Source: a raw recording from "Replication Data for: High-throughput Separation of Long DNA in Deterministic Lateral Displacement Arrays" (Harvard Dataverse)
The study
The authors drive purified, stained DNA by pressure through PDMS micropillar arrays designed to sort by size (deterministic lateral displacement), and test how DNA length, concentration and flow speed affect its sideways position. There are no cells or enzymes; transport is passive.

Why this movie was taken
It is one of many recordings, each at one pressure, made to compare inlet and outlet distributions of long and short DNA at several long-DNA concentrations. Here lambda phage DNA (48.5 kbp, 230 µg/mL) is mixed with a 0.25-10 kbp ladder (100 µg/mL) in 1x TE with Pluronic, at 50 mbar, mean speed in the gaps about 430 µm/s. Sample enters along one side beside DNA-free buffer. The view is the array outlet region. Two grey panels show the same region simultaneously: left lambda (YOYO-1), right ladder (YOYO-3); sides and dyes are inferred, panels are not registered and bleed-through is uncorrected. Pillars are unstained, pitch about 18 µm, gaps 2.8 µm. Flow is inferred to run right to left. Widefield, 10x, 1.6 µm/pixel; 220 consecutive frames 51.7 ms apart, 50 ms exposure, from 24.27 to 35.60 s of a 60 s recording. Flow start time is unknown. Moving DNA is motion-blurred and apparent pattern motion may be aliased. Contrast is fixed separately for each panel.

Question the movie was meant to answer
How are the long and short DNA distributed across the array outlet at this concentration and pressure, and does this vary over time?

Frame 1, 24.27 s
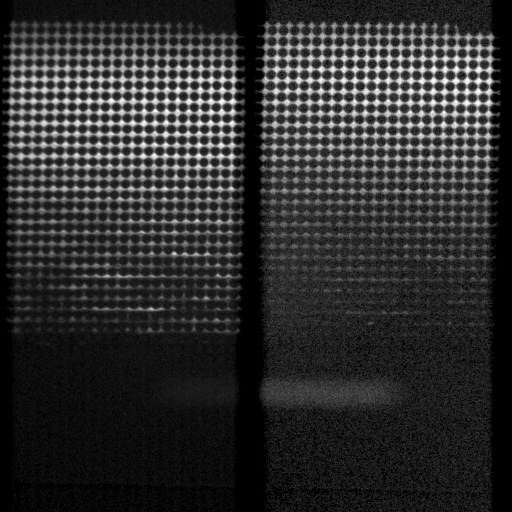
The system is purified DNA carried passively by pressure-driven flow through a pillar array; there are no cells or enzymes. In deterministic lateral displacement, coils small relative to a critical size follow the streamlines and keep, on average, their lateral position. Larger coils are bumped by successive pillars and drift sideways along the array tilt. Lambda DNA (48.5 kbp, coil radius probably near 0.7 µm) is soft, so shear can stretch it and change its effective size. At 230 µg/mL its coils should also overlap roughly twofold in the feed (400 µg/mL is about four times the overlap concentration, PMC10893274), making the solution viscoelastic. The test is whether sorting still works under these conditions and stays steady.

Here at the outlet, both species are already present. The ladder is most concentrated near one lateral edge, peaking about six rows in, and thins gradually across the array, whereas lambda peaks only about two rows further in but reaches the opposite edge in strength. Lambda is thus displaced on average, but modestly, and the two overlap broadly.

Lambda's far side is patchy, with bright strands threading about six pillar spacings. That exceeds one stretched molecule plus roughly one pitch of blur, so these are probably files or entangled groups of molecules. Fainter matching strands in the ladder panel may be dye bleed-through. One frame cannot show whether this patchiness varies with time.

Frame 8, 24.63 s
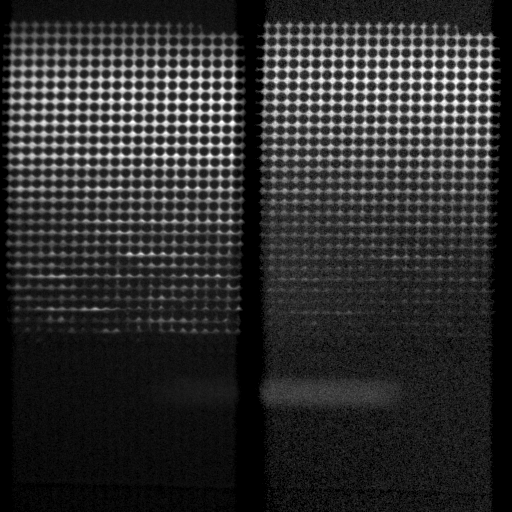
Lambda DNA's patchy far side is being carried through the array, so its local concentration at the outlet changes within tenths of a second. The long strand near the outer edge advances about five pillar spacings right to left in 0.36 s, roughly 260 µm/s. Another group nearer the sample side moves about four. Because these groups span several spacings and shift by less than one per frame, aliasing is unlikely to reverse the direction.

The strands stay in their rows, but with a row shift of one in fifty even coils that follow the streamlines change row only about once per 50 pillars. Lane keeping over five pillars therefore says nothing about bumped or zigzag motion. The outer strand remains about six spacings long, so its molecules disperse little. Entanglement could hold them together, though independent molecules sharing a lane could also travel in file.

The ladder-panel strands move in step with lambda's, consistent with bleed-through but also with co-transport. Nearer the sample side, both broad gradients look unchanged: the fluctuations ride on a mean distribution that is steady over this short interval.

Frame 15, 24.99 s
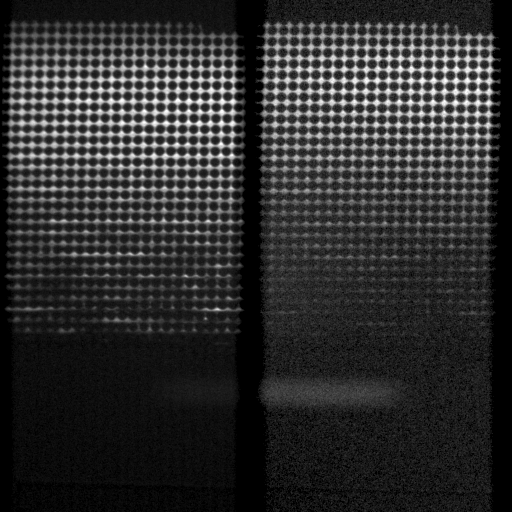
Lambda DNA keeps reaching the outlet in successive packets, so the far-side load is intermittent while the bulk stays steady. As the long outer strand begins to leave the view, a second bright group enters upstream in the same row, with roughly 13 pillar spacings of dimmer lane between them. This row may be a favoured path for strongly displaced molecules, but two passages could be chance.

Both the outer strand and the file nearer the sample side advance about five spacings, near 250 µm/s. That is below the mean gap speed, as expected because flow slows in the wider spaces between gaps, so it need not mean sticking. The inner file has now kept its row for about nine pillars, still well short of the 50-pillar shift period, so this fits streamline-following as well as bumping. It remains about seven spacings long, so neighbouring molecules share similar speeds whether or not they are entangled.

Ladder-panel strands again match lambda's, leaving bleed-through and co-transport unresolved. Both broad gradients are unchanged.

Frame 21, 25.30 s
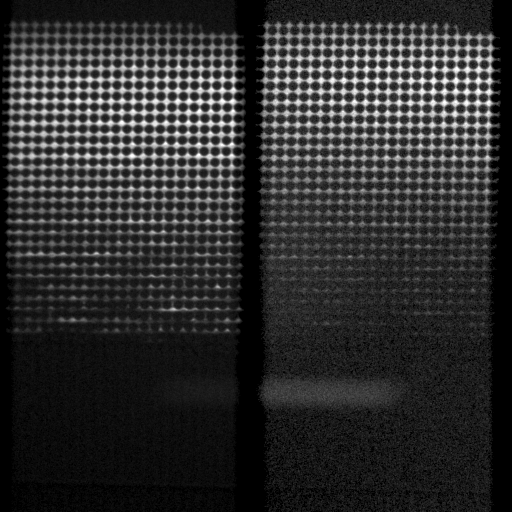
Lambda DNA clears one packet from the outlet while the next moves in, so the load in this outer row rises and falls over fractions of a second. The first strand has left, leaving a dim lane. The second group advances about four pillar spacings in 0.31 s, near 220 µm/s, with a compact bright head and a fainter tail that still reaches the upstream edge. Its DNA is thus unevenly loaded along the lane, as a loose cluster or an uneven file would be.

The inner file moves on about four spacings in its own row, now followed for roughly 13 pillars. Coils that follow the streamlines would change row only once in about 50 pillars here, so bumped and zigzag motion remain indistinguishable. Its bright segments keep roughly the same spacing, so they travel at similar speeds. Near the outer group's head, a faint arm reaches into a sideways gap between pillars; some DNA may be crossing lanes or briefly draped around a pillar, but the resolution cannot tell.

Matching ladder-panel strands add no new discrimination, and both broad gradients hold steady.

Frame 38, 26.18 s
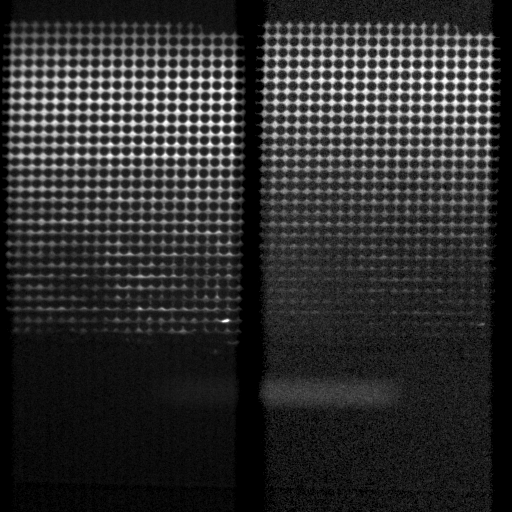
Lambda DNA on the far side keeps changing its load and now brings in a compact clump. The clump enters from upstream in the second-outermost lane and advances roughly 1.5 pillar spacings in 0.16 s. Its image is under one spacing long, and much of that is motion blur, so the object itself is small but exceptionally bright. It is probably condensed or tightly entangled DNA, though a stained particle is possible; its ladder-panel counterpart could be bleed-through.

The previous group behaves differently: its bright head evens out into a longer strand as it moves downstream, favouring a loose file over a rigid aggregate. Its favoured row is now lit along nearly its whole length, so supply there is uneven rather than strictly in packets.

Faint DNA also lies one or two spacings beyond the last filled row. The array ends there: beyond that row lies only a narrow channel along the scalloped boundary, plus one more short row upstream, where the boundary steps. Lambda has therefore spread to the array's far side, and the boundary limits any further displacement. The overall gradients of both species remain steady.

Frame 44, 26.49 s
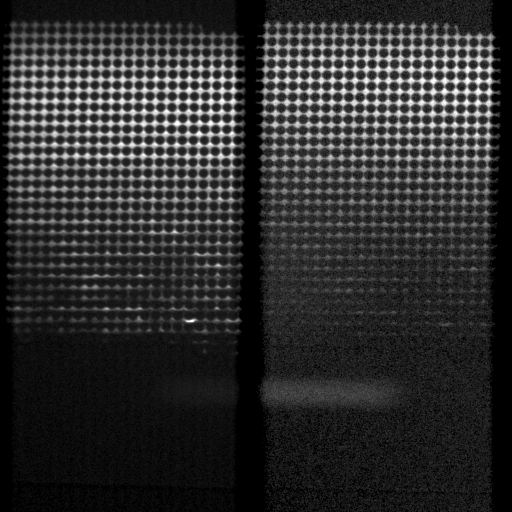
Lambda DNA's compact clump is carried along one lane while travelling more slowly than the looser strands. It covers about three pillar spacings in 0.31 s (about 180 µm/s), against roughly four (about 250 µm/s) for the strands nearer the sample side. It may be pressed closer to the pillars, floor or roof, where flow is slower, though its lane could simply be slower. The clump alternates between long and short once per spacing, as expected if it speeds up, and so blurs more, in each gap; real stretching could add to this. It stays bright and coherent, unlike the looser files.

The far-side packets now also look correlated across lanes. Bright stretches in several neighbouring rows move downstream together, followed by a dimmer zone and then another loaded group. A collective origin such as entanglement or uneven supply upstream is possible, but one example is weak evidence and chance alignment would look the same. The overall gradients remain steady.

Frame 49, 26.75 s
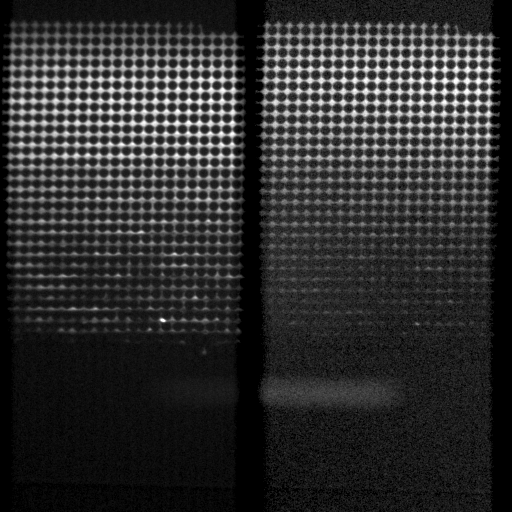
Lambda DNA's compact clump is still carried along its lane at a steady, comparatively slow pace, about 2.5 pillar spacings in 0.26 s (about 165 µm/s), while the strands nearer the sample side cover three or more. Its image switches between long and short in every consecutive frame, and it advances about half a spacing per frame. That fits repeated acceleration through each gap and slowing between gaps, so blur can explain the switching without real stretching. The clump neither frays nor visibly leaves material behind, unlike a loose file.

A dim zone and the loaded group behind it move downstream roughly three spacings together across several rows. Equal lane speeds alone would preserve such an alignment, so this does not establish a shared upstream cause.

Beyond the last well-filled row, a faint spot that had hopped slowly from pillar to pillar has now stayed at one site for about 0.7 s while other DNA flows past. That site is where the outermost short row ends against the step in the array's boundary, so the DNA is probably caught or held in slow fluid in this dead-end corner. The overall gradients remain steady.

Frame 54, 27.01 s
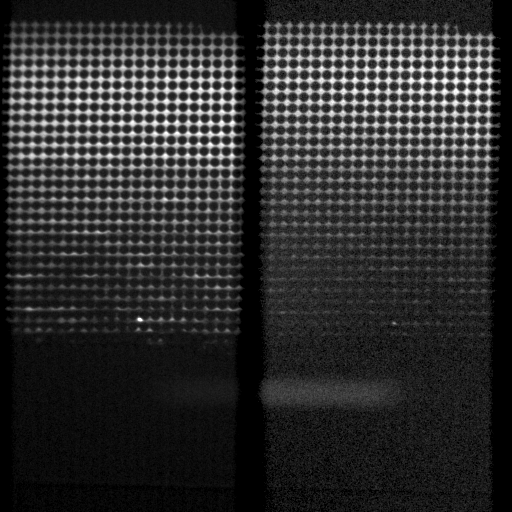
Lambda DNA's compact clump is now clearly the slow object on the far side. It covers a little over two pillar spacings in 0.26 s (about 155 µm/s), while a loose strand in the next lane toward the sample side covers roughly four (about 290 µm/s). Strands further in cover about three and a half. Neighbouring lanes should carry broadly similar flow, so the clump itself is probably retarded, by riding close to a pillar or wall or by brief contact. It stays in its lane and intact.

Because DNA travels at unequal speeds, cross-lane packets should shear apart with distance. Any correlation seen here would then favour a fairly recent shared cause, but this is tentative.

The faint spot held where the outermost row ends at the boundary step fades after about a second in place. Retention in that corner was therefore real but temporary, and other dim spots pass along the same fringe. The overall gradients of both species remain steady.

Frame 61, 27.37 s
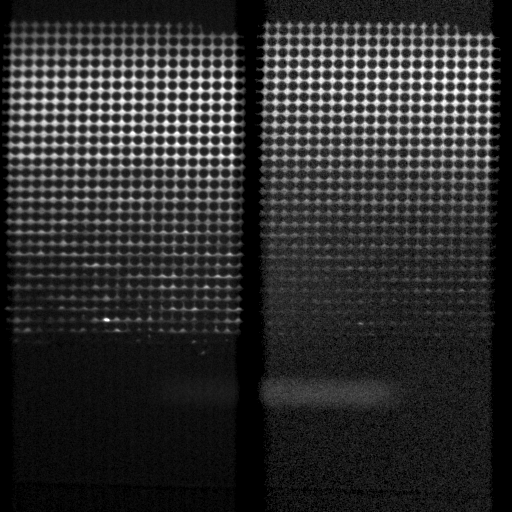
Lambda DNA's compact clump is now being outrun by loose DNA in its own lane, which makes retardation of the clump itself the better explanation. The clump advances about three pillar spacings in 0.36 s (150 µm/s). The far end of the strand trailing it closes from roughly four spacings behind to about three, and faint DNA now lies just ahead, where the lane was dimmer before. Loose molecules probably slip past it, though some could be shed from it. Since it stays bright and compact while others pass, it is probably a dense aggregate riding near a surface.

Lambda's next cross-lane load moves downstream as the strands ahead of it leave. Its leading ends are staggered, and lanes advance about four to five spacings (200–250 µm/s), so unequal speeds should keep smearing any shared origin.

A few faint spots pass two rows beyond the last well-filled lane, so a small fraction is displaced further than usual. Both broad gradients remain steady.

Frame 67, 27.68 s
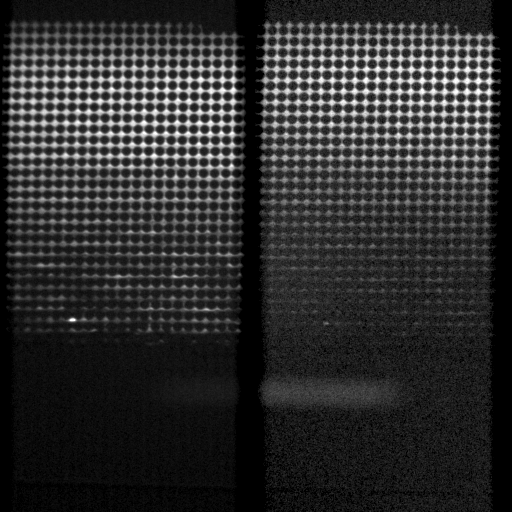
Lambda DNA's compact clump keeps moving as a retarded but unbound object. It covers nearly three and a half pillar spacings in 0.31 s (about 190 µm/s), up from about 140, while a bright segment several lanes closer to the sample side covers about four and a half (about 260 µm/s). Its speed wavers rather than falls, which argues against progressive sticking; varying position near a surface or brief contacts could cause this. Loose DNA in the other lanes also runs faster toward the downstream edge, so part of the gain may be shared.

In a lane between them, two bright segments travel with a nearly constant separation of about five spacings. Nothing visibly strong joins them, so equal speed in a shared lane is enough to explain a file without entanglement.

Near the outermost lanes, DNA shows repeatedly in the same sideways gap while the loaded group moves in around it. It may be briefly draped around a pillar or circulating in slow fluid, though successive molecules could look alike. The spots two rows beyond the last well-filled lane are gone, so such extreme displacement is intermittent. The five outermost lanes together now carry almost a fifth more lambda than average, while the overall gradients remain steady.

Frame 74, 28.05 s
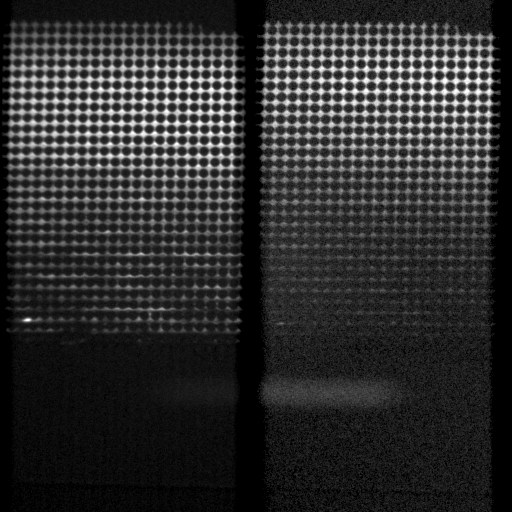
Lambda DNA's compact clump moves faster and almost matches the loose strand beside it, so the contrast between them has narrowed. It covers about four pillar spacings in 0.36 s (about 195 µm/s), while the strand in the next lane toward the sample side covers four to four and a half. The comparison is uneven, however: the strand is further upstream, and loose DNA in most lanes speeds up toward the downstream edge, reaching about 250 µm/s where the clump now is. The clump is probably still retarded for its place. It stays compact and in its lane as it nears the downstream edge.

Further in, the two segments that had kept a constant separation drift apart, from under six spacings to nearly seven, and the leading one spreads and dims. Faster flow downstream would stretch any file in this way, so this does not exclude a weakly linked group.

DNA occupies the same sideways gap near the outer lanes throughout, while the strand flows past it. Local retention, by draping on a pillar or trapping in slow fluid, is now more likely than chance passages.

The overall gradients hold, but a well-filled lane eleven from the outer edge has lost about a sixth of its DNA since 27.0 s, in both panels alike. The bulk is thus also reloaded lane by lane, more slowly than the sparse edge.

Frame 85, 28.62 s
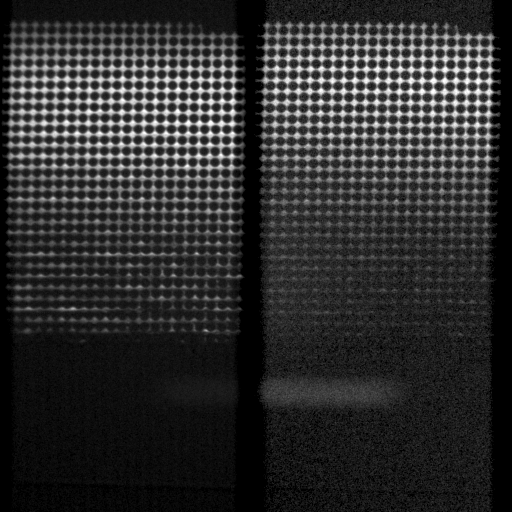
Lambda DNA's compact clump leaves the view intact at about 28.25 s, still in its lane at roughly 190 µm/s and with no visible deposit behind it. The system thus let this dense object through slowly but did not capture it, at least within view. Its ladder-panel counterpart disappears with it, as bleed-through or co-transport would predict.

The strand beside it carries on at about 210 µm/s and reaches the downstream edge, followed by a dimmer stretch of lane. The DNA in the sideways gap near the outer lanes holds its place for several tenths of a second while the strand passes, then fades. Retention was therefore temporary.

DNA now also bridges sideways gaps in several lanes further in, some at the same site over successive frames, mostly in the upstream half of the view, where DNA generally travels more slowly. It may be draped on pillars or caught in slow fluid; sideways motion driven by the elasticity of the concentrated DNA is a further, untested possibility. These bridges show no net lane change. The fifth lane from the outer edge passes its peak load and begins to empty, while the overall gradients remain steady.

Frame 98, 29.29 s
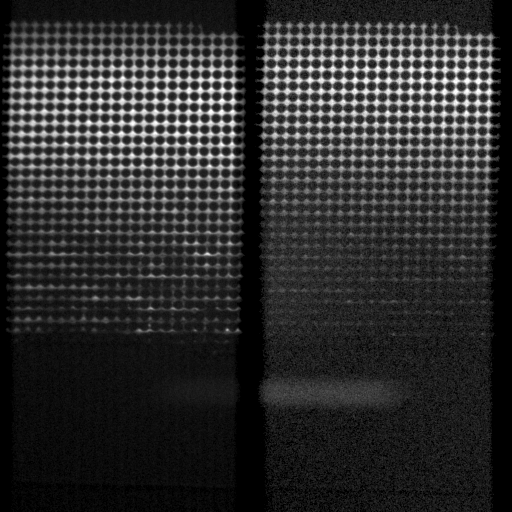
Lambda DNA's outermost lane now carries a bright-headed group that lags the DNA around it. Its head advances about five to six pillar spacings in 0.67 s (roughly 150 µm/s), while a segment two lanes inward covers about four in 0.31 s (near 240 µm/s). The lag is probably not special to this head: DNA in the upstream half of the outermost lane generally moves slower than in the lanes inside it, as drag from the nearby stepped boundary could explain. Brief contact with a pillar could add to it. A trailing file follows, and the head keeps its lane.

Bridging DNA further in stays at one sideways gap for about 0.3 s while lanes stream past, then fades. Others appear two spacings upstream and downstream and also persist over several frames. This supports brief local retention, by draping or slow recirculation, rather than sustained lane crossing.

Upstream, two adjacent lanes brighten together, but the far side as a whole is emptying: the five outermost lanes carry about a fifth less lambda than at 28.05 s. Faint spots two rows beyond the last filled lane have returned, so extreme displacement recurs. The overall gradients remain steady.

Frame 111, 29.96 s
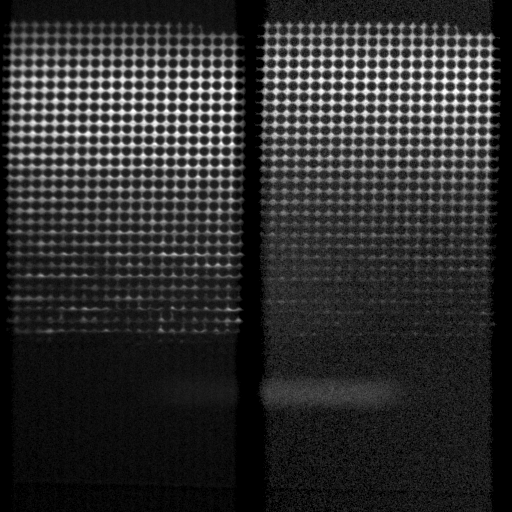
Lambda DNA's outermost group speeds up and loosens as it travels downstream. Its leading end covers roughly seven to eight pillar spacings in 0.67 s (about 200 µm/s, against about 150 before), approaching the strand two lanes inward. This follows the pattern of its lane, where DNA crawls upstream, close to the step in the array's boundary, and nearly catches up with its neighbours downstream. The lane's position-dependent flow therefore explains much of the earlier lag, and brief contact need not be invoked. The head dims and its trailing file becomes uneven as it travels, which fits separate molecules in a shared lane better than the coherent clump seen earlier.

Near the outer edge, DNA bridges the same sideways gap for about 0.2 s while its lanes flow past, and another bridge lies one spacing downstream. Short-lived draping or slow recirculation still fits, with no clear lane change.

A fresh load enters in two adjacent lanes just inside the outermost one, while the fifth lane falls to about four-fifths of its average after losing some 40% of its DNA since 28.1 s. Supply thus stays uneven from lane to lane. Ladder-panel counterparts again do not separate bleed-through from co-transport, and the overall gradients remain steady.

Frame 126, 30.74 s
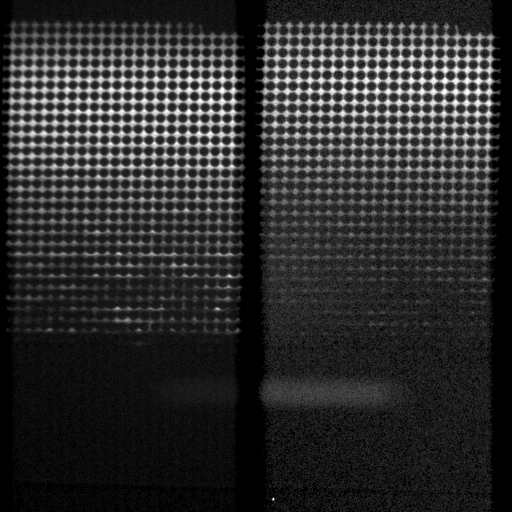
Lambda DNA's paired load crosses much of the outlet in two adjacent lanes, the second and third from the outer edge, almost in register. Its bright part travels roughly seven pillar spacings in 0.5 s (220–250 µm/s) in both lanes, which keeps the possibility of a shared upstream cause open, though equal lane speeds alone would preserve the alignment.

Beside it, in the outermost lane, a curved strand reaching into the sideways gap advances only about three to four spacings in the same time (near 125 µm/s). The load approaches from behind, draws level and then passes it. Unlike the earlier stationary bridges, this DNA keeps moving. It is in the upstream part of a lane that is generally slow there, which explains most of the lag; it may also catch briefly on successive pillars or carry a loop into slower fluid. The brighter bridge as the two draw level is probably overlap and does not show entanglement.

A new compact bright spot upstream in the third lane moves only about one spacing in 0.16 s, so another slow clump is possible. Ladder-panel counterparts still move with lambda, and the overall gradients remain steady.

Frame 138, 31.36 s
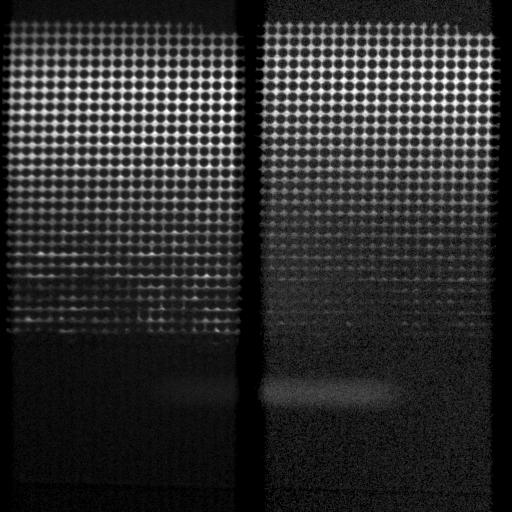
Lambda DNA has another slow object on the far side, but this one looks more deformable than the earlier clump. The spot noted upstream in the third lane from the outer edge advances about five pillar spacings in 0.62 s (roughly 150 µm/s), while the paired load ahead covers about eight (near 245 µm/s). Loose DNA is itself slower upstream, near 200 µm/s, so the spot's own delay is moderate. It opens into a U shape and then reaches into the sideways gap. That suggests flexible DNA, perhaps an entangled group catching briefly on pillars, rather than a condensed aggregate; a neighbouring molecule or blur along a curved path could add to the shape.

The paired load loses its register and fades, especially in the third lane, which fits separate molecules spreading out. A dim stretch follows, then a fresh load across the outer three lanes. The sixth lane also begins to fill from upstream.

Beyond the last filled row, a faint spot travels faster, near 375 µm/s. It runs in the last channel between the pillars and the array's boundary, which probably lets some DNA pass more freely. The overall gradients remain steady.

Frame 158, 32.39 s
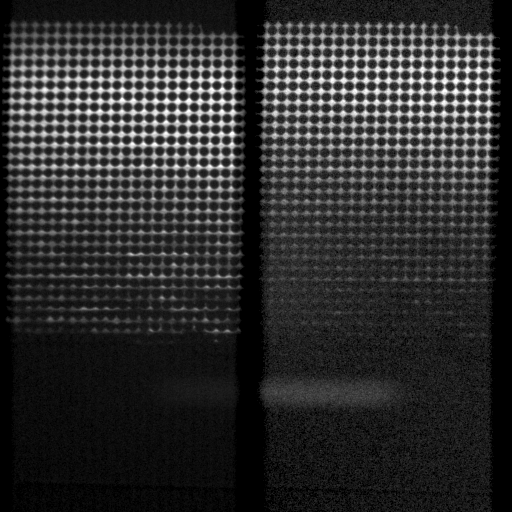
Lambda DNA's outermost lane now carries the slowest tracked object so far: a bright head advances only five to six pillar spacings in 1.03 s (about 100 µm/s), while a strand two lanes inward covers nearly six in the last 0.5 s (about 200 µm/s). It moves on at every step, so it is retarded rather than held. The upstream half of this lane is slow for all DNA (about 120–170 µm/s), and repeated contact with pillars or the boundary probably slows this head further. It alternates between compact and wider shapes, ending as a U around one pillar. Blur along a curved path could draw much of that shape, so it is weak evidence of flexible DNA.

A larger change lies further in: the sixth lane swells to nearly a quarter above its average load, and toward the end of this pulse DNA spills into the sideways gaps beside it, first upstream. A lane's load and its sideways bridging are thus probably linked.

The dim stretch passes downstream and the far-side lanes refill unevenly, including a bright strand entering the outermost lane. Beyond the last filled row, a faint curved streak spans three to four spacings; it may be fast DNA blurred in the boundary channel, or several molecules in line. The overall gradients remain steady.

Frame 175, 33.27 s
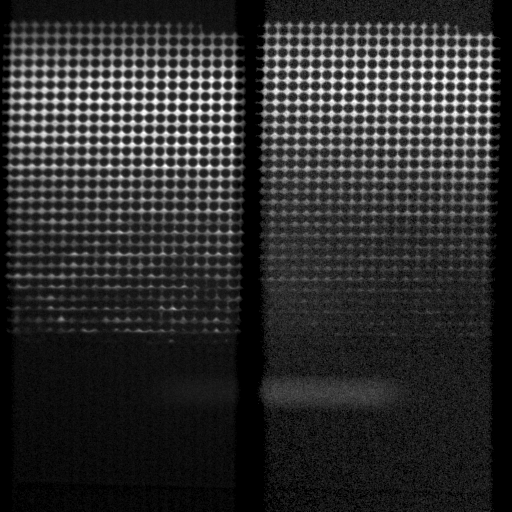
Lambda DNA's slow head in the outermost lane regains speed, so it was delayed rather than captured. It moves less than one pillar spacing in the first 0.16 s (about 65 µm/s), then averages about six over the whole 0.88 s (near 125 µm/s). The near-halt is slower than its lane and fits contact followed by release; part of the recovery is the normal rise in speed along this lane. The strand behind it, further upstream, is also slow (about 130 µm/s), whereas a short group three lanes inward covers over ten spacings (about 215 µm/s) without changing lane. The upstream part of the outermost lane thus remains slow.

The sixth lane's heavy load moves out, and as its tail passes, the sideways gaps beside it fill in roughly successive columns downstream. DNA bridges one of them for about 0.6 s while lambda streams past, among the longer retentions so far. Draping or slow recirculation still fits, now apparently fed by the passing load, without sustained lane crossing.

Beyond the last filled row, the latest spots are compact, with little blur, so the boundary channel is not uniformly fast. The overall gradients remain steady.

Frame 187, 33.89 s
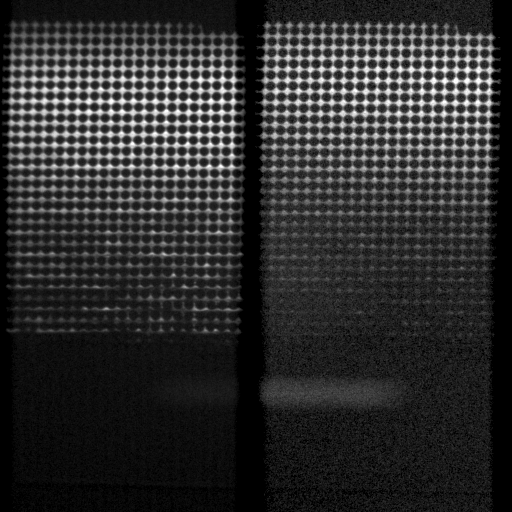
Lambda DNA's outer lanes turn over again. The load in the second to fourth lanes thins downstream while new DNA fills several neighbouring lanes upstream, including a bright strand in the third. Such cross-lane loads have been picked out several times, but neighbouring lanes rise and fall together only weakly, so chance alignment of independent files remains a serious alternative to entanglement or uneven supply.

The bright segment already in the third lane moves about six pillar spacings in 0.62 s (roughly 175 µm/s) without changing lane, while the outermost file, now in the downstream half of its lane, advances about seven (near 200 µm/s) as it fades. The outermost lane is thus slow only upstream and nearly normal here.

About six lanes in, a bright spot in a sideways gap stays at one pillar for 0.2–0.3 s, then dims as neighbouring DNA flows on. Fainter bridges multiply upstream as the new load arrives. Draping or trapping in slow fluid could explain both, and neither produces clear lane crossing. The overall gradients remain steady, while the sixth lane's pulse has drained back below average.

